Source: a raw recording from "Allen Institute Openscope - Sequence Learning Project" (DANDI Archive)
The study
Head-fixed mice on a running wheel passively watch three 2 s greyscale natural movie clips (A, B, C) while two-photon imaging covers four visual cortical areas. Random-order sessions come before and after training on the fixed sequence A-B-C. The project asks whether cortical neurons come to predict a learned sequence, and whether this is common to several areas.

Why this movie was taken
It is one of many recordings, not chosen for its content, and may be uneventful. Awake male mouse 680787 (110 days, Cux2-CreERT2;Camk2a-tTA;Ai93(TITL-GCaMP6f)), three earlier training sessions on record, 38 min into a random-order session. Area PM, 164 µm deep. GCaMP6f in upper-layer excitatory neurons brightens when a cell fires. Left: fluorescence. Right: dF/F against each pixel's median in this clip, 0% black to +29% white; flickering speckle is noise. Pixels 1.21 µm; 142 frames over 59.26 s (about 0.42 s each, four raw frames averaged), motion-corrected, smoothed; one plane. Onsets (s): grey -1.2; B 0.8, 2.8, 4.8, 6.8; A 8.8; grey 10.8; C 12.8, 14.8; A 16.8; C 18.8; grey 20.8; B 22.8; grey 24.8; A 26.8; grey 28.8; B 30.8; grey 32.8, 34.8, 36.8; B 38.8; C 40.8; grey 42.8; A 44.8; C 46.8; B 48.8; A 50.8; grey 52.8; A 54.8; C 56.8; A 58.8. Running: 0-1 cm/s.

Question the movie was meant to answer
Which cells, if any, change in fluorescence, when, and does this bear any relation to the clips, grey screen or running?

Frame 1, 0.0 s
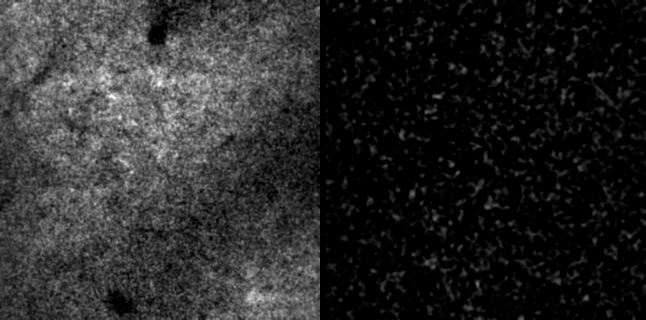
Excitatory neurons in upper layer 2/3 of area PM, a higher visual area that receives input from primary visual cortex, are at rest or firing too little to detect as the mouse sits nearly still before a grey screen, 0.8 s ahead of the first clip B. When such a neuron spikes, calcium enters through voltage-gated channels and binds GCaMP6f, which brightens quickly and fades over several hundred milliseconds, so a burst should light a cell body about 10-15 µm across for one or more of these 0.42 s frames. In mouse visual cortex, firing in this layer is usually sparse, and locomotion and arousal often modulate it.

The baseline fluorescence is mostly a diffuse haze, probably neuropil: densely packed dendrites and axons of labelled cells. Few somata stand out, and the dark gaps and broad shaded areas are probably blood vessels, which lack indicator and absorb light from tissue beneath. In dF/F, only scattered specks smaller than a soma appear; the slightly brighter short streaks in the upper-middle tissue are too small and brief to call a cell.

The recording now tests whether individual neurons respond repeatedly to particular clips or to grey. Random order, with little running, leaves sequence prediction hard to judge from this minute alone.

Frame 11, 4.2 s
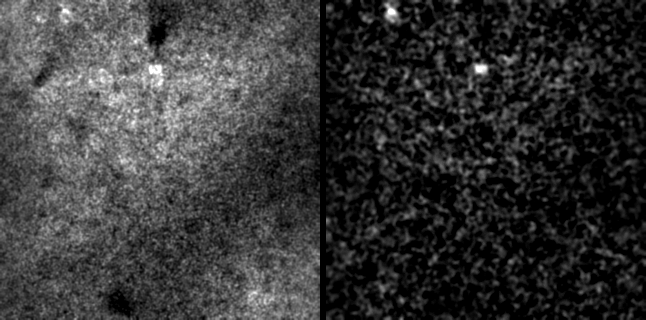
Two probable neurons have fired during the second showing of B, bringing the first convincing soma-scale activity. By 4.2 s, compact spots about the size of a cell body stand out in dF/F, one just below the vessel and the other nearer the tissue edge. Both were at background at 3.4 s, so they rose within 0.8 s, as expected when a brief burst admits calcium. The rest of the tissue shows at most a slightly raised haze, so firing is sparse.

Earlier, a thin straight process lit at 0.8 s and had dimmed by 1.3 s, probably a calcium transient in a dendrite or axon. Its timing at B's onset could be chance, since that frame may straddle grey and clip. Weak patches at 2.9 s did not last.

The two cells brighten about 1.4 s into B, but neither did at the matching point of the first B (2.1 s). That could be variable responsiveness or spontaneous firing; a slight focal shift, suggested by the vessel's changed outline, might contribute.

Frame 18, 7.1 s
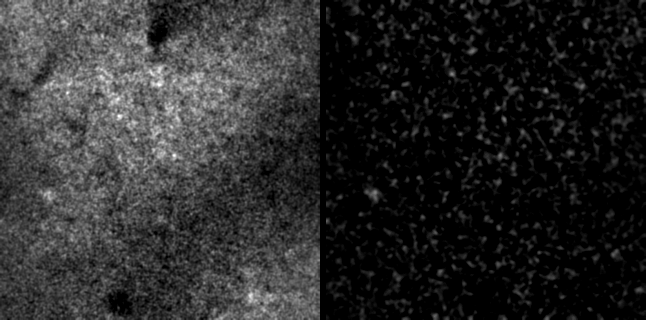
A small set of PM neurons brightens in turn through the third B, partly repeating the second. The cell just below the vessel, active at 4.2 s, is at background by 5.0 s and returns at 6.3 s, about 1.4-1.5 s into each clip. A mid-field cell and a cell near the tissue corner light together at 4.6 and again at 6.7 s, about 1.8-1.9 s in. Another cell, about 16 µm from that mid-field cell, stays bright from 5.9 to 6.3 s. All are dark at 7.1 s, when only a weak soma-sized patch shows elsewhere.

Different neurons may be driven by different moments of B, each firing briefly and then clearing its calcium. Two matches are weak evidence, though: the edge cell of 4.2 s did not return at 6.3 s. Small focal movements are a less likely cause than spiking, because the tissue stays in register, the vessel outline varies by only a few per cent, and single somata light while their neighbours stay dark. Clips A and C, and grey, should help separate clip-driven from spontaneous firing.

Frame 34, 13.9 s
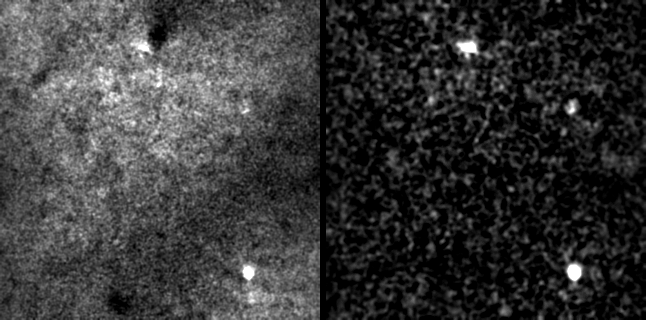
Different PM neurons fire as the clips change, and three of them give the strongest responses so far. The corner cell is faintly bright at 8.8 s as the fourth B ends, a weak third match to its late-B firing. A mid-field cell, dark at 8.4 s, saturates dF/F at 9.2 s, about 0.4 s into A, and is near background by 9.7 s. It stands out sharply in raw fluorescence while the haze stays low, so a spike burst explains it better than a focal shift. A weaker cell near the oblique vessel follows at 10.5 s.

Grey is not silent: 0.5 s after it begins, at 11.3 s, one soma brightens clearly for a single frame, before the tissue goes quiet at 11.8 and 12.6 s. In C, a cell near the far corner starts to rise at 13.4 s and saturates at 13.9 s, 1.1 s in, together with a cell at the vessel's margin and a weaker lateral cell. The margin cell lies about 30 µm from the B-active cell just below the vessel, so it is a different neuron, though it was faintly active late in B at 8.4 s. The haze also rises, probably neuropil activity. Each A and C response is still a single trial.

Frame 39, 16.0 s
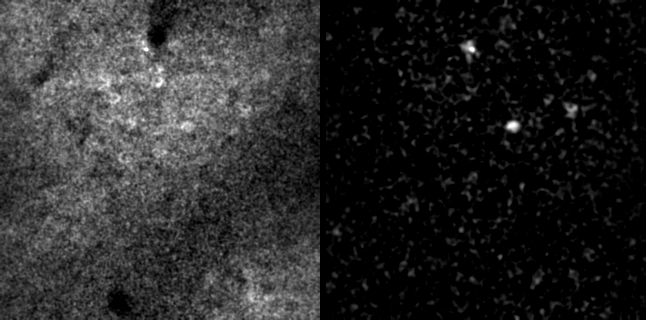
The second C gives the first C-to-C comparison, and PM's response repeats only in part. At 16.0 s, 1.2 s into the clip, the vessel-margin cell and the lateral cell are bright again, both at roughly half their strength 1.1 s into the first C. The far-corner cell that had saturated barely brightens, so its burst was either an unreliable response or spontaneous. It had dimmed by 14.3 s and vanished by 14.7 s, as expected when firing stops and calcium is cleared, while the vessel-margin cell stayed bright to 14.7 s.

Other neurons fire in between: two weaker cells appear at 15.1 s, one lasting to 15.6 s, and a central cell rises from faint at 15.6 s to the brightest at 16.0 s, with no counterpart at 13.9 s.

The haze is low at 16.0 s, so a general brightening does not explain the repeats. Several somata now show as rings, since GCaMP6f is largely excluded from nuclei; low haze alone would make them stand out, without a focal shift.

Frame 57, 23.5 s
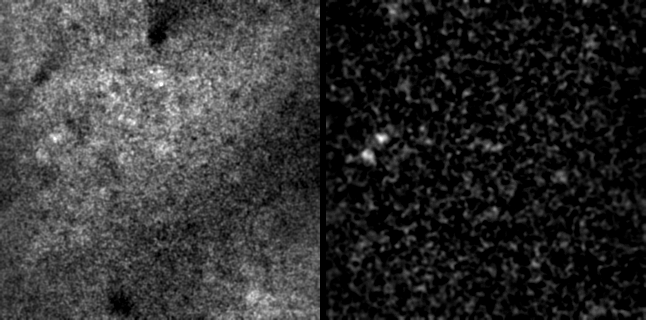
One PM neuron now gives the best evidence so far of a response tied to C: the lateral cell fires again 1.0 s into the third C, saturating dF/F from 19.8 to 20.6 s after appearing at 1.1 and 1.2 s into the first two. It is a clear ring in raw fluorescence and far brighter than at 16.0 s, so its timing holds while its strength varies. In primary visual cortex, natural-movie responses likewise come in brief episodes with stable timing and variable strength across weeks [PMC8397750]. The cell is not confined to C, though: it dims by 21.4 s in grey and then returns to full strength at 21.9 s, which is a fresh burst and not slow calcium clearance. It fades by 22.3 s.

Other cells are less reliable. The vessel-margin and central cells of 16.0 s are dark at 19.8 s, when somata near the oblique vessel and at the tissue edge fire instead. The strong A cell of 9.2 s is absent at 17.2 s, the same 0.4 s into A, although several other somata brighten modestly at 17.7 s.

At 23.5 s, 0.7 s into B, two somata about 27 µm apart light together, both dark in grey at 22.3 s. Shared input is possible, but this is one trial.

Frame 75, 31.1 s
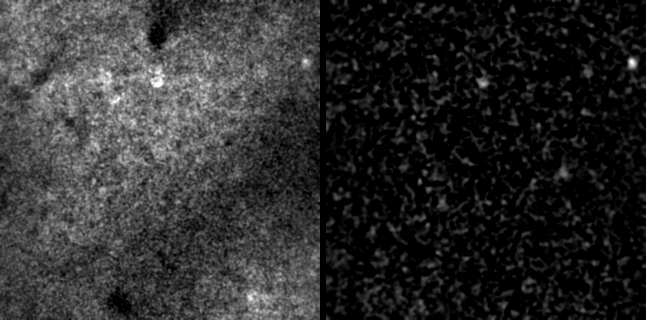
PM neurons keep firing as isolated, brief bursts, and a few in B now return at their earlier clip times. The edge cell of 4.2 s saturates dF/F at 24.0 s, 1.2 s into B, against 1.4 s before, and the corner cell brightens modestly at 24.8 s, 2.0 s in, as it did late in earlier Bs. A third soma beside the pair seen at 23.5 s saturates at 24.4 and 24.8 s while the pair is dim or dark; it was already bright 1.6 s into B, so B, not the change to grey, brackets its onset. All three are dark at 26.1 s.

The strong A cell of 9.2 s again shows no response at 27.3 s, 0.5 s into the third A, which further weakens an early-A preference. A central neuron instead saturates from 27.7 to 28.6 s, starting 0.9 s into A, where it was weakly active in the second A too. It is a bright raw-fluorescence ring against low haze, so spiking explains it better than a focal shift.

Grey again holds strong firing: no soma is active at 29.8 s, but one saturates at 30.3 and 30.7 s, about 17 µm from the B-active cell below the vessel and distinct from it. Only its fading remnant is left at 31.1 s, 0.3 s into B, when a different edge cell lights strongly. Running stays near zero, so it cannot explain these events.

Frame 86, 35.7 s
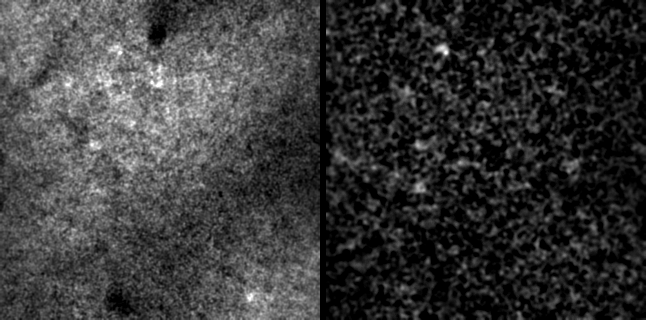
As B ends, the corner cell brightens again at 32.8 s, 2.0 s in, so this PM neuron has now lit late in five of the six Bs, once only faintly. That makes it the most repeatable cell so far; calcium lags spiking, so its spikes belong to the end of the clip. Earlier in this B, the strong edge cell of 31.1 s had dimmed by 31.5 s and was nearly dark by 31.9 s, when two other somata near the corner lit weakly, one at the site of the B-active edge cell of 4.2 and 24.0 s.

Neurons also keep firing without a clip. In grey a ring-shaped cell about 23 µm from the edge cell of 31.1 s saturates at 33.2 s and is dimming at 33.6 s, when another near the opposite corner responds. At 34.0 s the tissue is almost silent, with very low haze. The opposite-corner cell is weakly bright again at 34.9 s.

At 35.7 s, 2.9 s into unbroken grey, haze rises across the field, a soma below and beside the vessel brightens strongly, and two mid-field cells brighten more weakly. With no clip and little running, this is probably spontaneous activity or an arousal shift engaging neuropil, though slight axial movement could raise the haze too. Single clip-timed bursts therefore deserve caution; repeats carry more weight.

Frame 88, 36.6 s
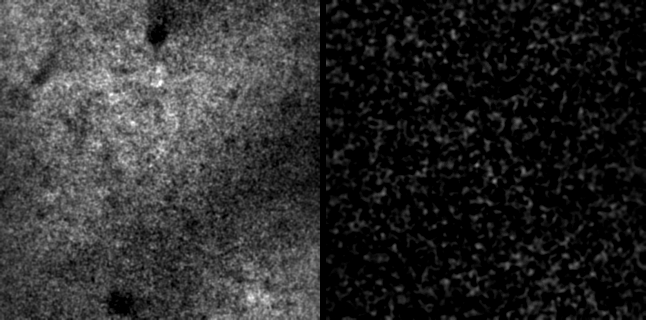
PM's rise in the unbroken grey period subsides within about 0.9 s, and no soma is left active. The strongly active soma below and beside the vessel is already near background at 36.1 s. One of the two mid-field cells keeps a faint soma-sized signal until then and is gone by 36.6 s. So fast a fall fits a brief burst, since GCaMP6f loses much of its signal within a few hundred milliseconds once calcium is cleared.

The haze falls with the cells but only about halfway back to its low level at 34.0 s, so neuropil activity probably subsided more slowly, or was still fluctuating. In primary visual cortex, stimulus-independent neuropil fluctuations are coherent over at least 200 µm [PMC5519560], which fits a rise and fall shared by the whole field and supports a short spontaneous or arousal-linked event. The haze dims unevenly, so a small axial movement could account for part of the change, although the tissue stays in register. With grey on throughout and little running, neither the rise nor the fall has an evident trigger in the stimulus or in locomotion.

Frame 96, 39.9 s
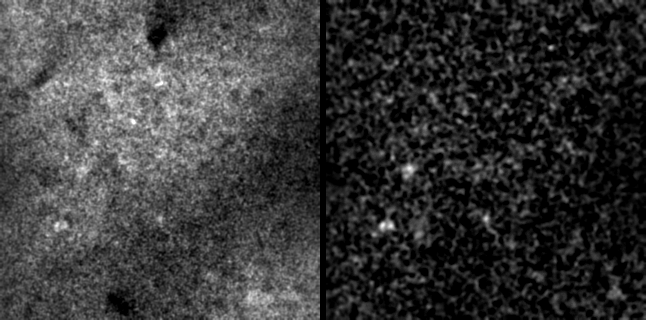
PM neurons fire strongly again with no clip on screen, in the last second and a half of the long grey period. A mid-field cell, at background at 37.0 s, is rising at 37.4 s and saturates dF/F at 37.8 s. It falls to less than half by 38.2 s and saturates again at 38.7 s, so it probably fired two spike bursts with calcium partly cleared between them. At 38.2 s, a cell farther from the vessel rises from weak to saturated, one that also fired in grey at 30.3 s, and two neighbours brighten less. A small bright spot near the oblique vessel joins at 38.7 s. The mid-field cell is far brighter than its resting level while the haze stays moderate and the tissue stays in register, which favours spiking over a focal shift.

The 38.7 s frame may touch B's onset, yet this firing began more than a second earlier, so it is probably spontaneous; random order makes anticipation of B unlikely. The mid-field cell is still bright at 39.1 s and fades as B begins. At 39.5 s, 0.7 s into B, no soma is clearly active, so the pair seen at that moment of B at 23.5 s does not repeat. By 39.9 s a few other cells respond weakly, as the haze rises.

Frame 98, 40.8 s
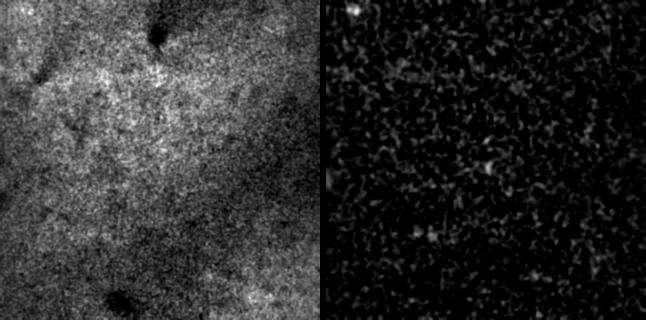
PM's corner cell brightens again as B ends, becoming the brightest soma at 40.8 s, so it has now lit 1.8–2.0 s into six of seven Bs. The last frame straddles the B-to-C change, but that record makes late-B spikes the likelier source. The edge cell of 4.2 and 24.0 s is also weakly bright at 40.3 s, 1.5 s in. Two neurons with different preferred moments could be reading successive features of the clip, with strengths that vary from trial to trial.

The two mid-field somata active at 39.9 s, one with a ring-like raw outline, have fallen to or near background by 40.3 s, as has a small spot with a thin tail, possibly a soma or dendrite. Calcium clearance after brief spiking fits this; the haze dims too, as neuropil activity subsides or, less likely, through slight axial movement. Another cell far from the vessel brightens at 40.3 s and leaves only a faint trace at 40.8 s.

No clear soma lights just below the vessel at 40.3 s, 1.5 s into B, which further weakens that cell's proposed B timing. Running stays near zero.

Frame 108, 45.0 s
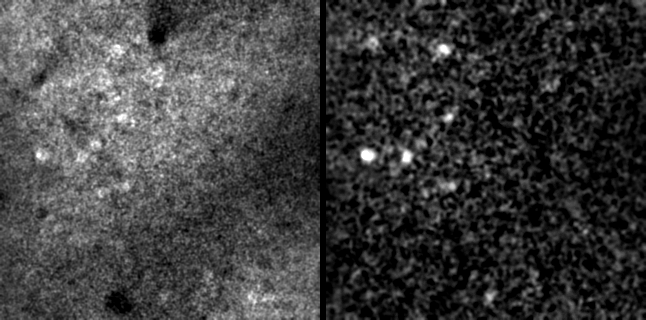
A PM neuron beside the oblique vessel fires one of the strongest bursts yet during C. Dark at 40.8 s, it saturates dF/F at 41.6 and 42.0 s, 0.8 and 1.2 s into the clip, and is at background by 42.9 s. It outshines the surrounding haze in raw fluorescence, so spiking, not focus, explains it. The cell that fired near this vessel in the third C lay about 18 µm away and is a different neuron, so this is still a single C response.

The neuron that burst in grey at 38.2 s brightens again, weakly at 41.6–42.0 s and as a clear ring at 42.9 s as grey begins. It is gone by 43.7 s, when the tissue is almost silent.

Activity then builds before A. Several somata brighten at 44.1 s, still well inside grey, and others follow at 44.6 s, a frame that may touch A's onset. At 45.0 s, 0.2 s into A, a group of somata lights together, three of them saturating, while haze reaches its highest level so far. A response to A's onset may add to this, but the rise began in grey, like that at 35.7 s, so a spontaneous or arousal-linked component is likely. The tissue stays in register, which makes a focal shift a weaker explanation.

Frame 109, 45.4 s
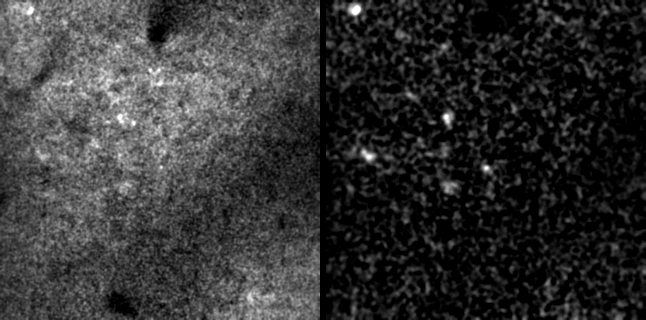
PM's group burst near A's onset breaks up within about 0.4 s, with each neuron following its own course. By 45.4 s, 0.6 s into A, one strongly active soma is back at background and another, closer to the vessel, nearly so. The brightest of the group is still visible but much dimmer, as expected if spiking stopped and calcium is being cleared.

A mid-field cell stays about as bright, and one farther from the vessel keeps a weak soma-sized signal, so these probably spiked again. The corner cell, dark at 45.0 s, now saturates dF/F and stands out in raw fluorescence, which favours a new burst. This is the site that brightened late in most Bs, so the neuron is not exclusive to that clip, unless two overlapping cells contribute. A second new spot is smaller than a soma, perhaps a process or the edge of a cell.

The haze falls too, probably as neuropil activity subsides, though slight axial movement could add to it. One trial cannot establish an A response.

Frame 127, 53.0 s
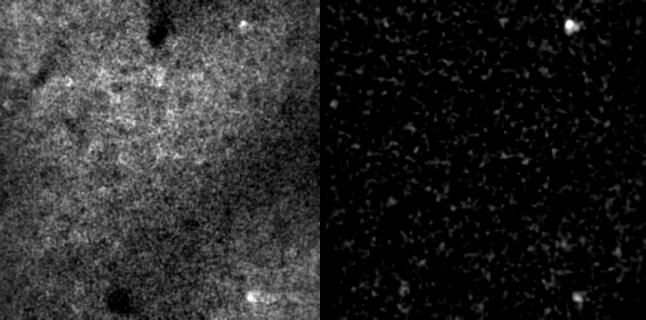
PM neurons now repeat within A and within C. In A, a soma near one tissue corner saturates dF/F at 45.8 s, 1.0 s in, and again at 51.7 s, 0.9 s into the next A. A mid-field cell, weakly active from 45.0 to 45.8 s, saturates from 51.3 to 52.1 s, 0.5–1.3 s in; in raw fluorescence it shines compactly with a thin process, probably a dendrite. The brightest soma of the 45.0 s group returns weakly at 50.9–51.3 s, and the cell that lit late in B fires again 0.5 s into A. Different cells thus favour different moments, with variable strength.

In C, the oblique-vessel neuron of 41.6–42.0 s fires again at 47.9 s, 1.1 s in, more weakly, and an edge soma last seen 1.0 s into the third C saturates beside it.

Other firing has no such match. The near-vessel cell of the 45.0 s group bursts again at 46.2–46.7 s. A soma faint at 46.7 s peaks at 48.8 s, as C ends, and fades early in B. The tissue is almost silent at 50.4 s. The corner A cell dims by 52.5 s, then saturates again at 53.0 s as grey begins, so it spiked anew. Running averages about 1 cm/s for parts of this stretch, too little to test its effect.

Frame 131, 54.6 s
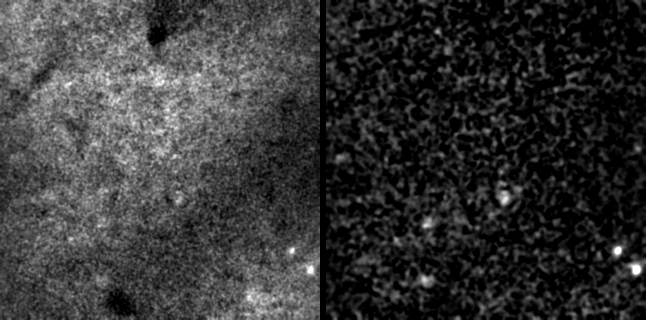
PM's upper-layer neurons fall silent in this grey period and then become active again before A is due, so the return probably has no visual trigger. The corner soma saturated at 53.0 s is at background by 53.4 s. A cell near the opposite end of that edge leaves only a faint trace then, and at 53.8 s no soma stands out, as expected once spiking stops and calcium is cleared.

At 54.2 s, two weak spots far from the vessel appear as haze starts to rise. At 54.6 s one persists and the other fades, while two more cells brighten, one ring-shaped. Two cells about 33 µm apart at the tissue edge saturate dF/F and stand out in raw fluorescence, which favours spike bursts over focal shift.

The last frame may touch A's onset at 54.8 s, but the rise began earlier. It resembles the grey-period rises at 35.7 s and from 44.1 s, so A's onset is not needed to start such an event, even though cells that repeat within A may join it. A spontaneous or arousal-linked event is likelier; running averages about 1 cm/s here, too little to judge, and slight axial movement could add to the haze.

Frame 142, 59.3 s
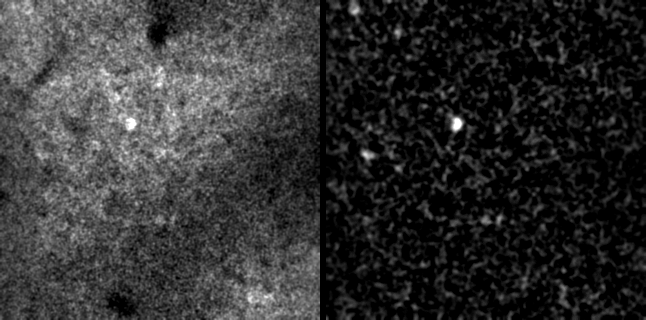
PM ends the minute with sparse bursts passing between neurons, several of which now repeat a clip moment for a second or third time. In A, the mid-field cell of 45.0–45.4 s saturates again at 55.1–55.5 s, 0.3–0.7 s in. The corner soma saturates at 55.9 s, 1.1 s in, its third consecutive A at about one second. The edge pair that began firing in grey fades through A; by 56.3 s one is near background and the other faint, and another soma brightens.

In C, the oblique-vessel neuron is bright from 57.6 to 58.4 s, peaking 1.2 s in, so the same neuron has fired about 0.8–1.6 s into three consecutive Cs after none of the first three. The edge soma of 19.8 and 47.9 s joins weakly at 58.0 s. The strongest burst, in a cell also active 1.1–1.5 s into the previous C, lasts from 58.0 to 58.8 s and is nearly gone by 59.3 s. Then a neighbour of the 55.5 s cell, about 13 µm away, saturates 0.5 s into A; it also fired in grey at 37.8 s, so it is not tied to A.

Haze is highest in this last stretch, at 55.1 and 57.2 s, partly alongside running that averages about 1 cm/s. That is too slight to test locomotion. Clip-timed responses and spontaneous firing evidently coexist, both varying in strength.

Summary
Upper-layer excitatory neurons in PM, a higher visual area, spike sparsely. Each burst admits calcium that binds GCaMP6f, so a soma brightens for one to a few frames and fades as calcium is cleared. Over the minute, activity passed among small, changing sets of cells, but several came back at the same moment of the same clip. A corner cell lit as B ended (4.6, 6.7, 8.8, 24.8, 32.8, 40.8 s). A lateral cell fired 1.0–1.2 s into the first three Cs, a neuron beside the oblique vessel 0.8–1.6 s into the last three, and another soma about 1 s into three late As (45.8, 51.7, 55.9 s).

Firing did not need a clip. The lateral cell burst at 21.9 s in grey, other cells at 11.3, 30.3, 33.2 and 37.8 s, and somata rose with the haze, probably neuropil, at 35.7 s and from 44.1 and 54.2 s. The tissue stayed in register to within about 0.3 µm and the vessel outline varied little, so lateral movement does not explain the bursts; small axial shifts cannot be excluded.

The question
Yes for some cells, with variable strength. More cells repeated a clip moment in three or more trials than expected: A and C exceeded every control in which clip times were shifted against the traces, B did so mainly through the corner cell, and grey did not. The corner cell lit late in six of eight Bs but also fired about 0.5 s into late As. The lateral cell failed in the last three Cs, apart from a trace at 58.0 s. The early-A cell of 9.2 s never repeated. Running averaged 0–1 cm/s, so locomotion is untested, and one random-order minute cannot show sequence prediction.

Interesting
1. *Cells tied to one moment of a clip.* In two recordings of this mouse's PM made 7 and 9 days earlier, whose baseline images align with this one, the corner site brightened late in B and the late-A soma about 1 s into A. The lateral site did so 1 s into C strongly in the 7-day recording but hardly in the 9-day one. Moderate to high confidence in the timing, less in cell identity. V1 natural-movie responses show similar stable timing with variable gain [PMC8397750]. Register the sessions, segment the cells and test all trials against shuffled onsets.

2. *Joint rises of somata and haze.* Those at 35.7, 44.1–45.0 and 54.2–55.1 s began in grey, so they could reflect brief arousal or internally generated events. Moderate confidence that they occurred, low on the cause. Compare with pupil size and face movement, and estimate axial drift from a z-stack or an activity-independent red label.

3. *Neighbours active together.* Pairs about 27–37 µm apart lit at 23.5, 51.7 and 54.6 s, perhaps through shared input. Low confidence: they could arise by chance or neuropil contamination. Test whether correlation falls with distance after neuropil subtraction, against shuffled positions.

